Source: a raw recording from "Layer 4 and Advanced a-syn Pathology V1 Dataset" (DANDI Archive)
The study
Alpha-synuclein preformed fibrils, which seed Lewy-like aggregates, were injected into mouse primary visual cortex (V1). Neuronal calcium was then imaged in vivo in layer 4 (Scnn1a-Cre:GCaMP8s mice, 3-6 months after injection) and at a later stage (Thy1-jRGECO1a mice, 11-13 months).

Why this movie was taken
It is one of many runs, with or without visual stimulation, collected to follow V1 activity. Live mouse 1780, 3 months after injection, 300 µm deep; whether it got fibrils or was a control is not stated. The run is labelled DG, read as drifting gratings; stimulus times are not stored. Two-photon GCaMP8s, mainly in layer 4 excitatory neurons, brightens when they fire; it does not label aggregates. Left: fluorescence, fixed contrast. Right: dF/F of the same field against each pixel's 30th percentile in this clip, 0% (black) to +80% (white); fine speckle is noise, embossed edges are tissue motion. Imaged at 10 Hz, 4 raw frames averaged per frame (0.4 s); 150 frames, 0-59.6 s, cut from a 1500-frame run. Rigidly aligned and smoothed; no bleaching correction. Brief events are blurred by averaging. Scale not recorded; the view may be rotated or mirrored. The clip was not chosen for its content and may be uneventful.

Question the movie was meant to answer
Which cells or areas in this field, if any, change in calcium signal during the run, when, and are any changes isolated or shared?

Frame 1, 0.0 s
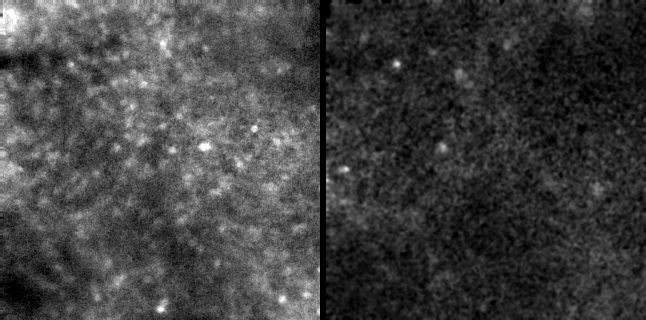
Layer 4 excitatory neurons of primary visual cortex, the main cortical targets of visual thalamic input, fill this field along with their interwoven dendrites and axons. When such a cell fires, calcium enters through voltage-gated channels and binds GCaMP8s, which brightens within milliseconds in mouse V1 (PMC10060165) and fades more slowly as calcium is pumped out. In healthy mouse V1, drifting gratings usually drive sparse, orientation-selective subsets of cells. The study asks whether seeded alpha-synuclein pathology alters such activity, but this animal's treatment is unknown and aggregates are unlabelled.

At the start, the network is already raised: a diffuse dF/F of about 12% covers the field, and a few scattered sites stand above it. Two are small and compact, about 40% above their surroundings, perhaps processes or small optical slices through somata. Others are broader and dimmer, one with a faintly darker centre, as expected for a soma whose nucleus excludes the indicator. Because each is separated from the next by tissue at the diffuse level, they look like individually active elements. The brightest resting spots, including the one near the middle of the field, barely stand out in dF/F, so their brightness probably reflects high indicator content or steadily raised calcium. The dark band near one edge is probably a blood vessel's shadow. When these signals began cannot be known.

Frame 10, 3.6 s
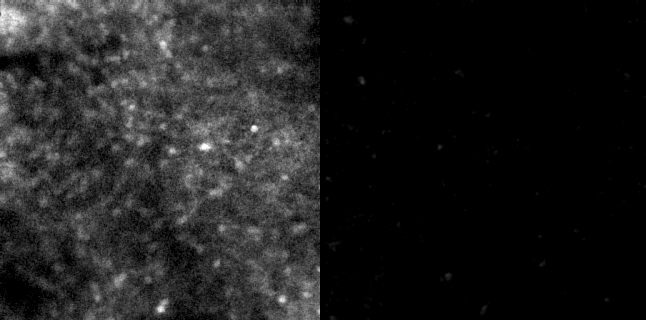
Layer 4 neurons or their processes fire in a brief, staggered sequence that ends with several active together, and then the whole field goes quiet. The two compact sites active at the start fade within about a second. By 0.8 s other sites have lit up, including one near the far corner and an elongated one above the centre, which stays strong to 1.6 s and fades by 3.2 s. At 1.6-2.0 s it overlaps with at least four more: a compact, probably somatic site lower down, one of the bright pair at the lower edge, one to its left and one toward the vessel-shadow side. Around these, a diffuse rise builds on the side away from the shadow, as expected if many dendrites and axons share input.

Between 2.8 and 3.6 s, the field loses about a fifth of its fluorescence, leaving only faint specks in dF/F. Synchronous input probably ended. Fine structure keeps its pattern through the fall, so a focal shift is unlikely, though a blood-volume change could add to it. Without stimulus times, a grating response cannot be assigned.

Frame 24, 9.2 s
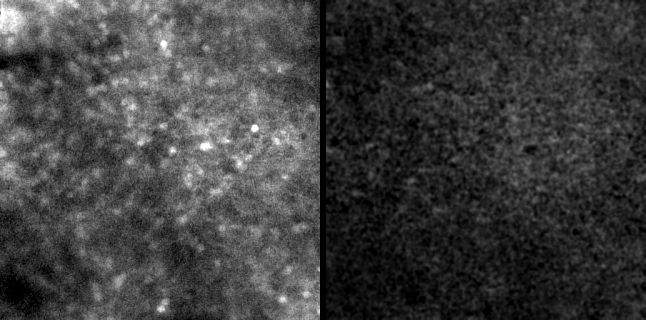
Layer 4 now changes mostly as a whole, with no single neuron clearly standing out. The quiet deepens to 4.4 s, when dF/F disappears across the field. A diffuse signal is back by 5.2 s and wavers to 7.2 s. It then collapses a second time, almost as deeply, at 7.6-8.0 s. It is back by 8.8 s and reaches its highest level of this interval at 9.2 s, about 11%, strongest in the bright tissue away from the vessel shadow.

GCaMP8s in interwoven dendrites and axons would give this texture if many processes shared waxing and waning input, from gratings or from changes in cortical state such as arousal. Stray light from a display should raise dF/F most in the darkest tissue, which is not the pattern here. At 9.2 s, the bright central spot rises less than the tissue around it, as expected if much of its fluorescence does not follow calcium. Fine structure keeps its pattern from trough to peak, so a large focal shift is unlikely. The second trough, about 4 s after the first, makes the earlier drop look like part of a repeating cycle rather than a lasting end of input.

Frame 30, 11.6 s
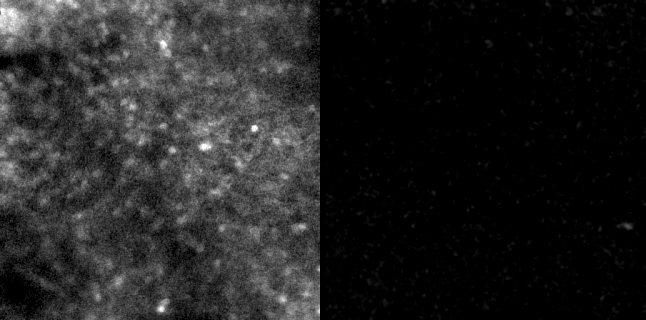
Layer 4 loses its shared signal for a third time, while one small element near the edge farthest from the vessel shadow stays active. The diffuse rise holds to about 10.0 s, dips at 10.4 s and recovers fully at 10.8 s. At 11.2 s it thins, most in the lower tissue, and by 11.6 s it is almost gone everywhere. The compact element is clear by 10.8 s and outlasts the collapse, so it probably reports local firing in a soma or process. The round bright spot, right of the central one, is also raised at 10.0 s and subsides by 10.8 s.

GCaMP8s decays fast enough for such a drop if shared input ceased. The fall seems too abrupt for blood volume alone, and fine structure keeps its pattern, so a large focal shift is unlikely. Even the darkest tissue dims, but in proportion less than mid-bright tissue, so the loss of added stray light does not explain it. The collapse comes about 4 s after the last one, which itself came about 4 s after the first. The central spot's dark patch in dF/F comes and goes as the tissue around it rises and falls, with no matching displacement, so it probably reflects a weakly responsive structure.

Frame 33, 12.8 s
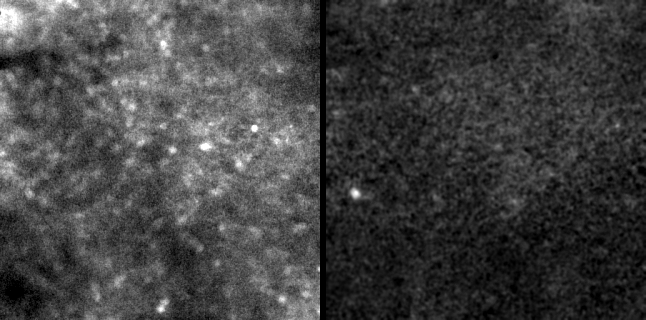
A single layer 4 neuron or process begins firing while the rest of the network is still quiet, and the shared signal then returns around it. The active element, on the same side as the vessel shadow but further from it, is about 20% above its surroundings at 12.0 s, 40% at 12.4 s and 55% at 12.8 s, with no paired dark edge to suggest motion. GCaMP8s rises faster than this, so the climb probably reflects repeated spikes or a burst rather than one spike. The element near the opposite edge fades over the same period, so the two are not co-active.

The diffuse signal is only faint specks at 12.0 and 12.4 s, mostly on the active element's side, then jumps across the field by 12.8 s. It is strongest in the central and upper tissue opposite the vessel shadow and weaker lower down. That unevenness favours shared input to the neuropil over a uniform light change. The local firing clearly came first, during the third trough, which follows those at 4.4 and 8.0 s at roughly 4 s spacing. That spacing suggests a regular drive, but whether the element and the shared signal answer the same one cannot be told.

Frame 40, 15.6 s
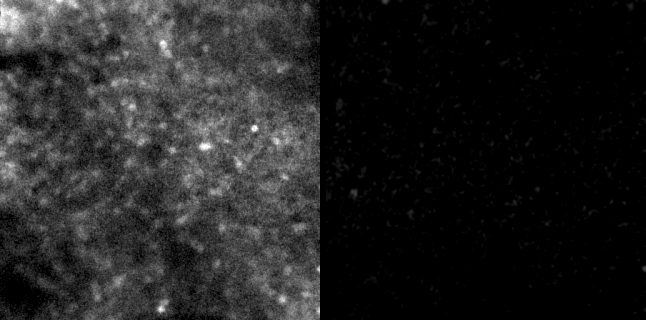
The single active layer 4 element winds down while the shared signal around it is still raised, so the two follow separate time courses. Its GCaMP8s signal weakens steadily from 13.2 s, has halved by 14.4 s and is only a trace at 15.6 s. A fade this gradual probably reflects firing that tapers off, along with slow clearance of a large calcium load. The surrounding network's signal lasts to 14.8 s with one dip, then thins at 15.2 s and is nearly gone at 15.6 s.

A faint broad patch below the central bright spot, perhaps a few weakly active processes, is present at 12.8-13.6 s and lost by 14.4 s. Meanwhile the diffuse rise spreads into the lower tissue and becomes more even, which weakens the support its unevenness gave for neuropil input. Fine structure keeps its pattern through the collapse, so a large focal shift remains unlikely. This is the fourth collapse at roughly 4 s spacing, after 4.4, 8.0 and 12.0 s. Shared input that ends on a regular schedule, such as repeated grating presentations, would fit, although no stimulus times confirm it.

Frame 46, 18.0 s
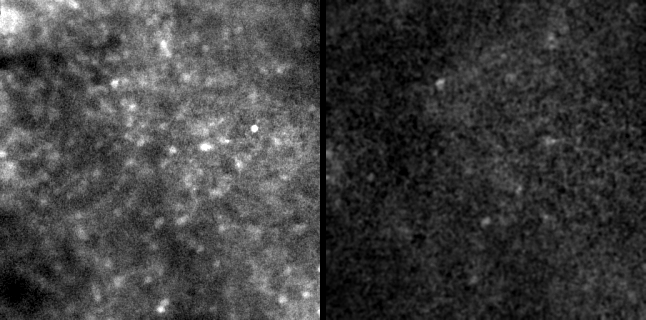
Several layer 4 elements become active together at 18.0 s as the shared signal returns, the clearest coupling of local and diffuse activity since the first seconds. The strongest lies just beyond the end of the vessel shadow and brightens in raw fluorescence too. Another, right of the central bright spot, has a thin extension, probably a neurite. Weaker sites appear near the upper edge and below the centre. Most peak in the last frame, so their duration is unknown.

Before this, the previously active element is still just visible at 16.0 s. The diffuse signal then jumps almost evenly at 16.4 s, and fades by 17.6 s, first in the upper tissue opposite the vessel shadow. One of the bright pair at the lower edge brightens at 16.8-17.2 s while that fade is under way, so local firing does not simply track the field. At 18.0 s the central and upper tissue leads instead. This changing regional pattern, now with discrete sites, favours real shared input, such as a grating or arousal shift. The rise at 16.4 s again follows a trough about 4 s after the previous one.

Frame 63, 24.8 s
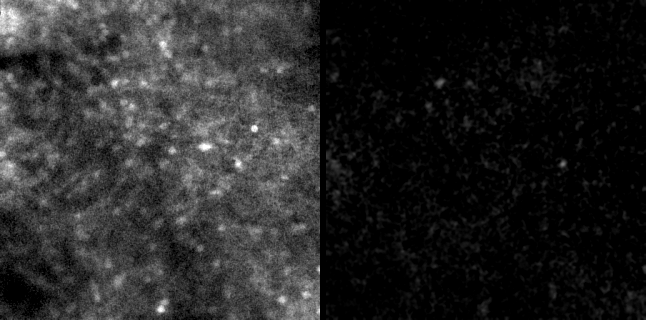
Neighbouring layer 4 elements near the end of the vessel shadow fire at different times rather than as a group. The sites seen at 18.0 s have mostly faded by 19.2 s, so that shared burst was brief. At 20.8 s a different compact element, just beside the earlier strongest one, switches on within one frame and brightens in raw fluorescence too. It stays about 50% above its surroundings to 22.0 s, remains strong at 22.4 s while the diffuse signal falls, and has more than halved by 23.6 s. That independence points to local firing in a soma or process, with calcium then being cleared.

The shared signal dips at 19.6 s and returns at 20.0 s as a broad patch in the tissue around the round bright spot, spreading by 20.4 s. It is still raised at 21.6 s, and after one more dip it collapses at 24.4-24.8 s. A dark-bright pair beside the round bright spot at 20.0-20.4 s marks motion, so nearby changes then are uncertain.

At 24.0 s the earlier element near the shadow brightens again, together with one below and right of the central bright spot, and both outlast the collapse. A field-wide light or detection change could not explain these isolated sites.

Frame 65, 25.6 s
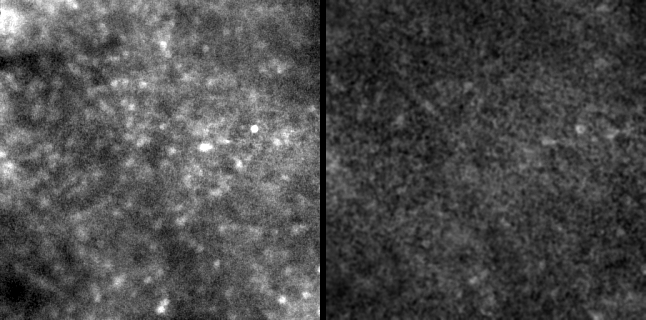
Layer 4's shared signal returns over less than a second, and it builds unevenly. By 25.2 s GCaMP8s has risen mainly in the tissue below the vessel shadow and toward the lower centre, while the side opposite the shadow stays closer to baseline. By 25.6 s the rise covers almost the whole field. This staggered onset fits shared synaptic input reaching different parts of the neuropil at different strengths better than a uniform light change.

The two isolated elements, which had risen together at 24.0 s, do not join in. The one near the shadow is fading at 25.2 s, and the one below and right of the central bright spot lasts until then but is nearly lost by 25.6 s. Their firing was probably brief, and it ended as the shared signal came back.

At 25.6 s a thin process right of the central spot and a site further right brighten, perhaps active neurites. However, the round bright spot nearby shows only a rim in dF/F, and the central spot's neighbour dims in fluorescence, so tissue motion may contribute to all of these.

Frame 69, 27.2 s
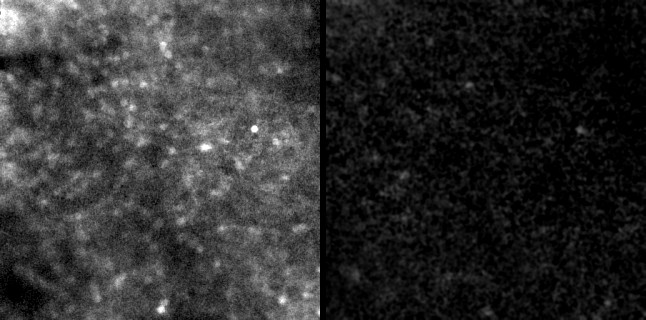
One layer 4 element, the round bright spot on the side away from the vessel shadow, gives the strongest local event so far while the shared signal around it is falling. Its dF/F jumps to a filled, near-maximal spot at 26.0 s, then fades stepwise until only a faint mark remains at 27.2 s. GCaMP8s would produce this fast rise and slower fall after a short burst, as calcium is cleared. No paired dark edge appears and other bright spots do not flare, so motion alone is unlikely, though a small focal shift could exaggerate it. The rim at 25.6 s may therefore have been partly the onset rather than only motion. Whether it is a soma or a process is uncertain.

The thin process right of the central spot is lost by 26.0 s. The shared signal ebbs to 26.4 s, rebounds widely at 26.8 s and falls to a few per cent by 27.2 s, most completely opposite the shadow. Shared input could flicker this fast. The tissue between bright spots again changes more, in proportion, than the spots themselves, which a pure change in light or detection would not produce.

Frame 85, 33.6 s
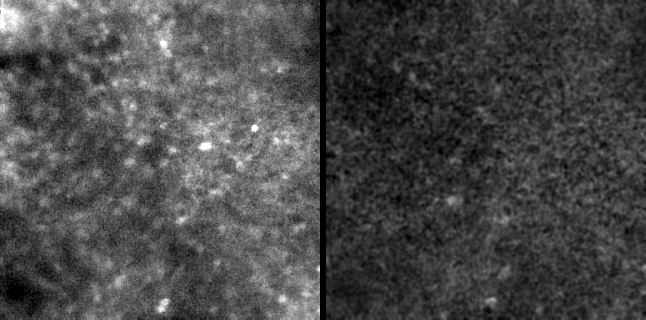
Two layer 4 elements are active together while most of the network is quiet. By 28.0 s dF/F has vanished across the field. At 29.2 s GCaMP8s is bright in an element left of and below the central bright spot, and in one just beyond the vessel shadow. Both are compact, probably somata or thick processes. They peak at 29.6 and 30.0 s, about 50% and 40% above their surroundings, are weaker by 30.4 s and are only specks by 31.6 s, as expected if brief firing ended and calcium was cleared. Both rise again, more weakly, at 32.8-33.6 s. This repeated pairing makes shared drive likelier than coincidence.

The diffuse signal returns partially at 29.2 s in lower and far tissue, is lost again by 31.6 s, and covers the field at 33.6 s, weakest near the shadow. The upper member of the bright pair at the lower edge begins to brighten in that last frame.

At 28.4 and 31.6-32.4 s even dark tissue falls below its usual level, but proportionately less than mid-bright tissue, so the loss of added stray light does not explain it. The two troughs are again about 4 s apart.

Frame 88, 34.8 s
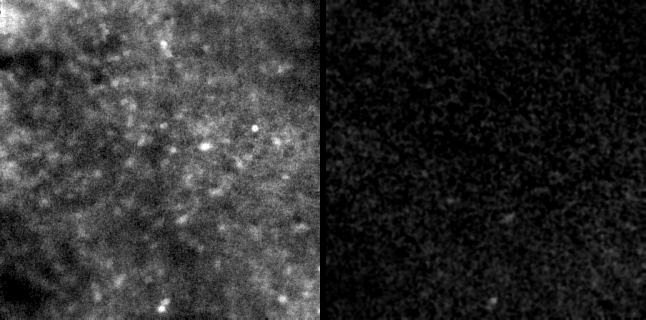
Two separate layer 4 elements reach their peak together at about 34.0 s, as the shared signal begins to collapse around them. One is the compact spot below the centre, the other the upper member of the bright pair at the lower edge. Both are already about 20% above their surroundings at 33.6 s and double by 34.0 s. The spot below the centre then fades quickly and is a trace at 34.8 s. The lower-edge element is still near its peak at 34.4 s and half of it remains at 34.8 s, so its firing probably went on longer. The earlier element left of them is already fading at 34.0 s, so the overlap may reflect staggered local firing rather than one common drive.

The lower-edge site fills and fades without an obvious paired dark edge, so it probably reports calcium.

The diffuse signal ebbs slightly at 34.0 s, then drops sharply by 34.4 s, most completely in upper tissue opposite the vessel shadow, and only a few per cent remain at 34.8 s. Withdrawal of shared input followed by calcium clearance would give this uneven fall; a uniform light or detection change would not.

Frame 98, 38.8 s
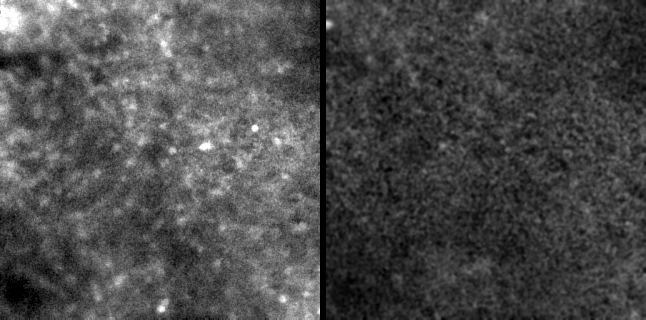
Layer 4 stays silent from 35.2 to 36.4 s, then its shared signal returns in steps without any clear firing by single neurons inside the field. The last traces of the two elements active at 34.0 s are gone by 35.6 s, in keeping with calcium having been cleared. GCaMP8s signal reappears weakly at 36.8 s and is lost again by 37.6 s except for specks in the lower tissue. It jumps at 38.0 s, strongest in that lower tissue, drops back to a few per cent at 38.4 s, and by 38.8 s is higher and more even.

The lower-first return fits shared input recruiting neuropil unevenly, perhaps with arousal or a grating. At 38.8 s the bright spots gain less, in proportion, than the tissue between them. That suits a signal carried mainly by neuropil, and the unchanged fine pattern gives no sign of a large focal shift. In other mouse studies, running both raises V1 activity and moves the brain; running was not recorded here.

One compact site in the bright tissue above the vessel shadow strengthens from 38.0 to 38.8 s, but it lies at the field's very edge, where motion could mimic firing.

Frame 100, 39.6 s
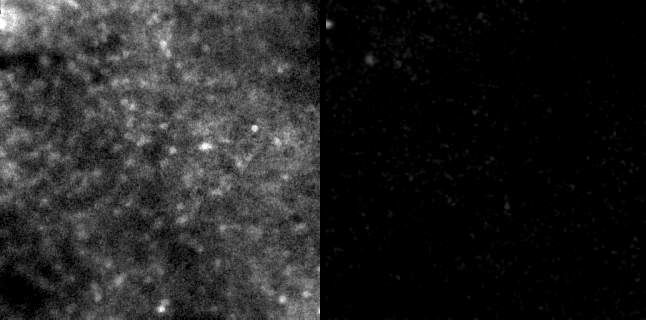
Layer 4 loses its shared signal within 0.8 s, while one small element near the end of the vessel shadow outlasts it. GCaMP8s signal has already fallen by 39.2 s, most clearly in the upper tissue opposite the vessel shadow, and lingers near the shadow and along the far lower side. By 39.6 s little but faint specks remains. Shared input ending unevenly fits this order better than a uniform light or detection change, and the fine pattern of the tissue stays the same.

The element near the shadow is discernible at 39.2 s and stands alone at 39.6 s, so it probably reports local firing in a soma or process. Its rise is modest, and the shadow's border makes it sensitive to motion. A weaker spot near the upper edge at 39.2 s does not last.

The compact site at the field's edge stays bright through the collapse, so it does not follow the shared signal, but motion there remains possible.

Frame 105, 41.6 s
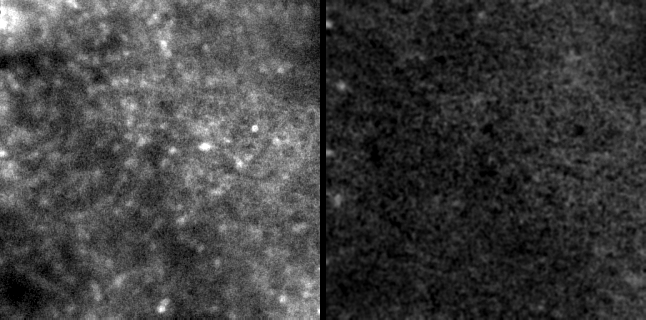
Layer 4 falls fully silent at 40.4 s, then its shared signal returns from the upper tissue opposite the vessel shadow. A faint flicker at 40.0 s in the far lower tissue does not last. By 40.8 s GCaMP8s has risen mainly in the upper field, with a soft, broad patch far from the shadow; the lower tissue joins by 41.2 s, and the rise is more even at 41.6 s. The previous return was lower-first, so the leading region is not fixed. Shifting input to neuropil could do this, but so could variable tilt or focus. The round bright spot becomes a dark hole in dF/F and looks hollow in fluorescence, which supports some focal contribution.

The element near the shadow is lost by 40.4 s, so its activity was brief. Two sites on the shadow side brighten at 41.2 s and persist, and a third, just below the shadow, is clear at 41.6 s. These are probably locally active somata or processes, though those at the field's edge could reflect motion.

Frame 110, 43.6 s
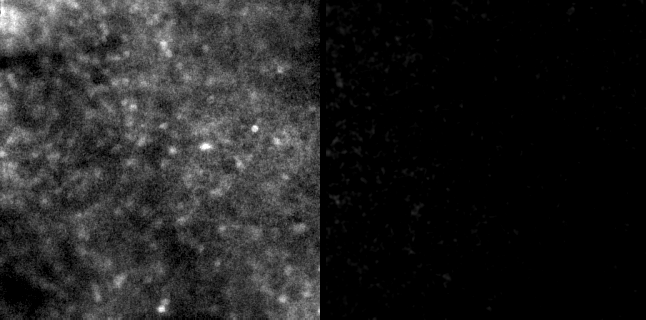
Layer 4's shared signal persists to 42.8 s and then collapses within 0.8 s, while the local activity near the vessel shadow dies away more gradually. The diffuse GCaMP8s signal strengthens at 42.0 s, dips for a single frame at 42.4 s and recovers almost evenly. It weakens at 43.2 s and is nearly gone at 43.6 s, with only faint specks left, mostly on the shadow side. The end of shared input followed by calcium clearance could give this fall, but the dip and rebound look more like field-wide flicker than a separate neural event.

The site just below the shadow and another further down that side weaken from 42.0 s and leave at most traces by 43.2 s, as expected if local firing stopped. A site at the upper edge flares only at 42.0 s.

The round bright spot remains a smaller dark hole at 42.0 and 42.8 s. A simple proportional light change should raise it like its surroundings, so focus, motion or real neuropil calcium probably contributes.

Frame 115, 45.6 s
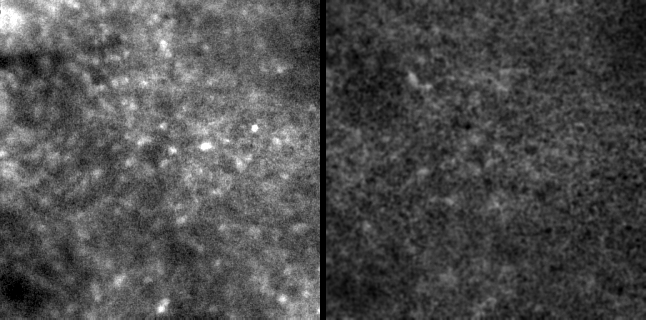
Layer 4 goes fully silent at 44.4 s, then regains its shared signal together with local activity, rather than after it. GCaMP8s rises diffusely at 44.8 s, most clearly in a soft patch of upper-central tissue, holds a similar level at 45.2 s, and jumps across most of the field by 45.6 s. It stays weakest beside the vessel shadow and in the dark corners.

A compact element just beyond the shadow's end appears at 44.8 s, is strongest at 45.2 s and is joined by a short extension at 45.6 s, perhaps an active soma or dendrite with a neurite. Two broad neighbouring patches below and left of the central bright spot stand out at 45.2 s and are faint against the higher background by 45.6 s. The element by the shadow and the patch further left are the same pair that fired together at 29.2-30.8 s. Cells that share a preferred stimulus or a common input would pair up like this.

This patchy onset fits shared input recruiting some cells and neuropil more strongly, whether from a grating or from arousal. The silence at 44.4 s comes 4 s after the one at 40.4 s.

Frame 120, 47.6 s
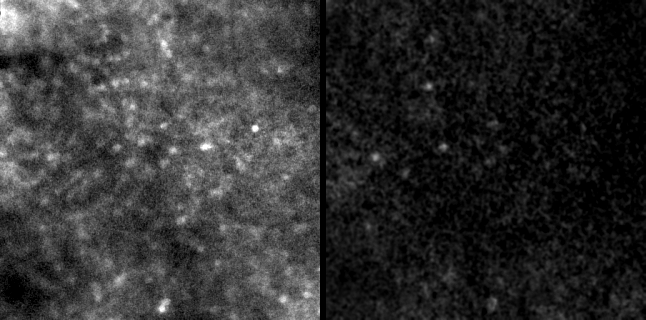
A layer 4 element left of the central bright spot fires while the shared signal around it is dipping, so its activity is not simply a share of the network's rise. It appears abruptly at 46.4 s, about 50% above its surroundings, stays bright at 46.8 s, then weakens through 47.6 s. GCaMP8s would rise and decay this way after a short burst in a soma or thick process, and no paired dark edge suggests motion. A broader patch near the lower edge brightens earlier, at 46.0 s, peaks at 46.4 s and is nearly gone by 47.2 s. Both sites were also active in the first seconds of the clip, together with one on the vessel-shadow side that brightens again here at 47.2-47.6 s. This loose group may share a preferred stimulus or input.

The diffuse signal is strongest in the lower tissue at 46.0 s, dips, rebounds at 46.8 s and falls to a few per cent by 47.6 s, lingering mainly on the shadow side. Shared input that shifts between regions would fit.

As it falls, that shadow-side site and another beyond the shadow's end stand out at 47.6 s. The element active near the shadow at 45.6 s had largely faded by 46.0 s.

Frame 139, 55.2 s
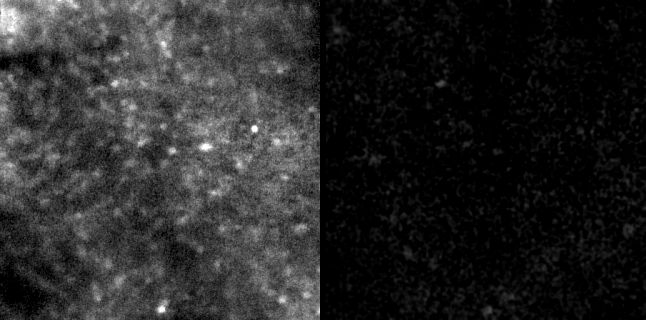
Layer 4 produces the broadest cluster of local activity in the clip so far, building from 48.0 s to at least five compact or patchy elements raised together at 48.4-49.2 s over only a modest shared signal. They lie mostly on the vessel-shadow side and in the central tissue. Several brighten in fluorescence too, and no paired dark edges appear, so co-active somata or processes are likelier than motion. Their common timing fits shared drive to a subset of cells, from a grating or arousal.

They do not switch off together. The element below the central bright spot peaks at 48.4 s and again at 49.6 s, and another further toward the shadow side at 48.8 and 50.0 s; the latter leaves a trace at 51.2 s. GCaMP8s normally clears faster than that after one short burst, so firing probably recurred. A third element of the cluster brightens again at 52.0-52.8 s, while the field is almost silent.

After near-silence at 51.6 and 53.2 s, the shared signal is back at 53.6 s, strongest opposite the shadow, with a different set: an element beyond the shadow's end, the central spot's neighbour and, at 54.0 s, the round bright spot. Focus could exaggerate the bright spots' gain. By 55.2 s only a faint trace of the first remains.

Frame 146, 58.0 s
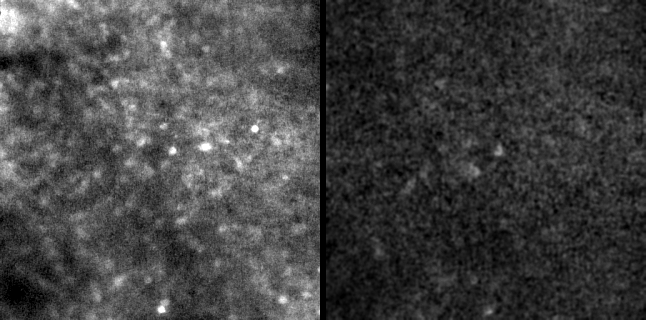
Layer 4 falls silent by 56.0 s, and then a few elements resume activity as the shared signal returns. From 56.4 s, and clearly at 56.8 s, GCaMP8s is raised in the element beyond the vessel shadow's end, in the central spot's neighbour and in a weaker site between them, over a low diffuse rise. The same three were active at 53.6-54.0 s, so they probably share drive across two successive cycles of the field signal. The element beyond the shadow stands out most at 57.2 s, persists at 57.6 s and is weak by 58.0 s, as expected if a run of firing ended and calcium was cleared.

The central spot's neighbour fades at 57.6 s and brightens again at 58.0 s. It is then joined by a broad patch beside it and an elongated streak toward the shadow side, perhaps a soma and a process. Their turnover fits partly separate local firing.

The diffuse signal jumps at 58.0 s, most strongly in upper tissue opposite the shadow. Shared input could recruit both neuropil and cells, and the tissue shows no displacement or change in fine pattern that would point to motion instead.

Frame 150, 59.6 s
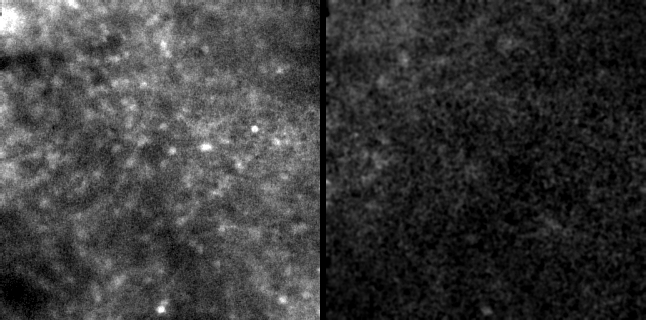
Layer 4 ends the clip with local activity passing from the central tissue to elements near the vessel shadow, while the shared signal flickers around it. At 58.4 s the diffuse GCaMP8s signal drops by about half, yet the central spot's neighbour and the patch beside it stay bright, so they do not merely follow the field. Both are weaker by 58.8 s and gone or nearly so by 59.6 s, as expected once firing stops and calcium is cleared. The lower-edge element peaks at 58.4 s and is weak by 59.6 s.

The diffuse signal rebounds at 58.8 s, strongest in the upper tissue, then withdraws from the side opposite the shadow and stays raised near the shadow. Waning shared input could be regional in this way. A compact element just below the shadow's end flares at 59.2 s and leaves a trace at 59.6 s, beside another weak site.

Across the clip, brief local events in single elements or small groups are the firmest evidence of firing. The shared signal has mostly risen and fallen about every 4 s, which suggests a regular external drive, probably the grating sequence. Without stimulus times this stays an inference, and nothing here reports alpha-synuclein pathology.

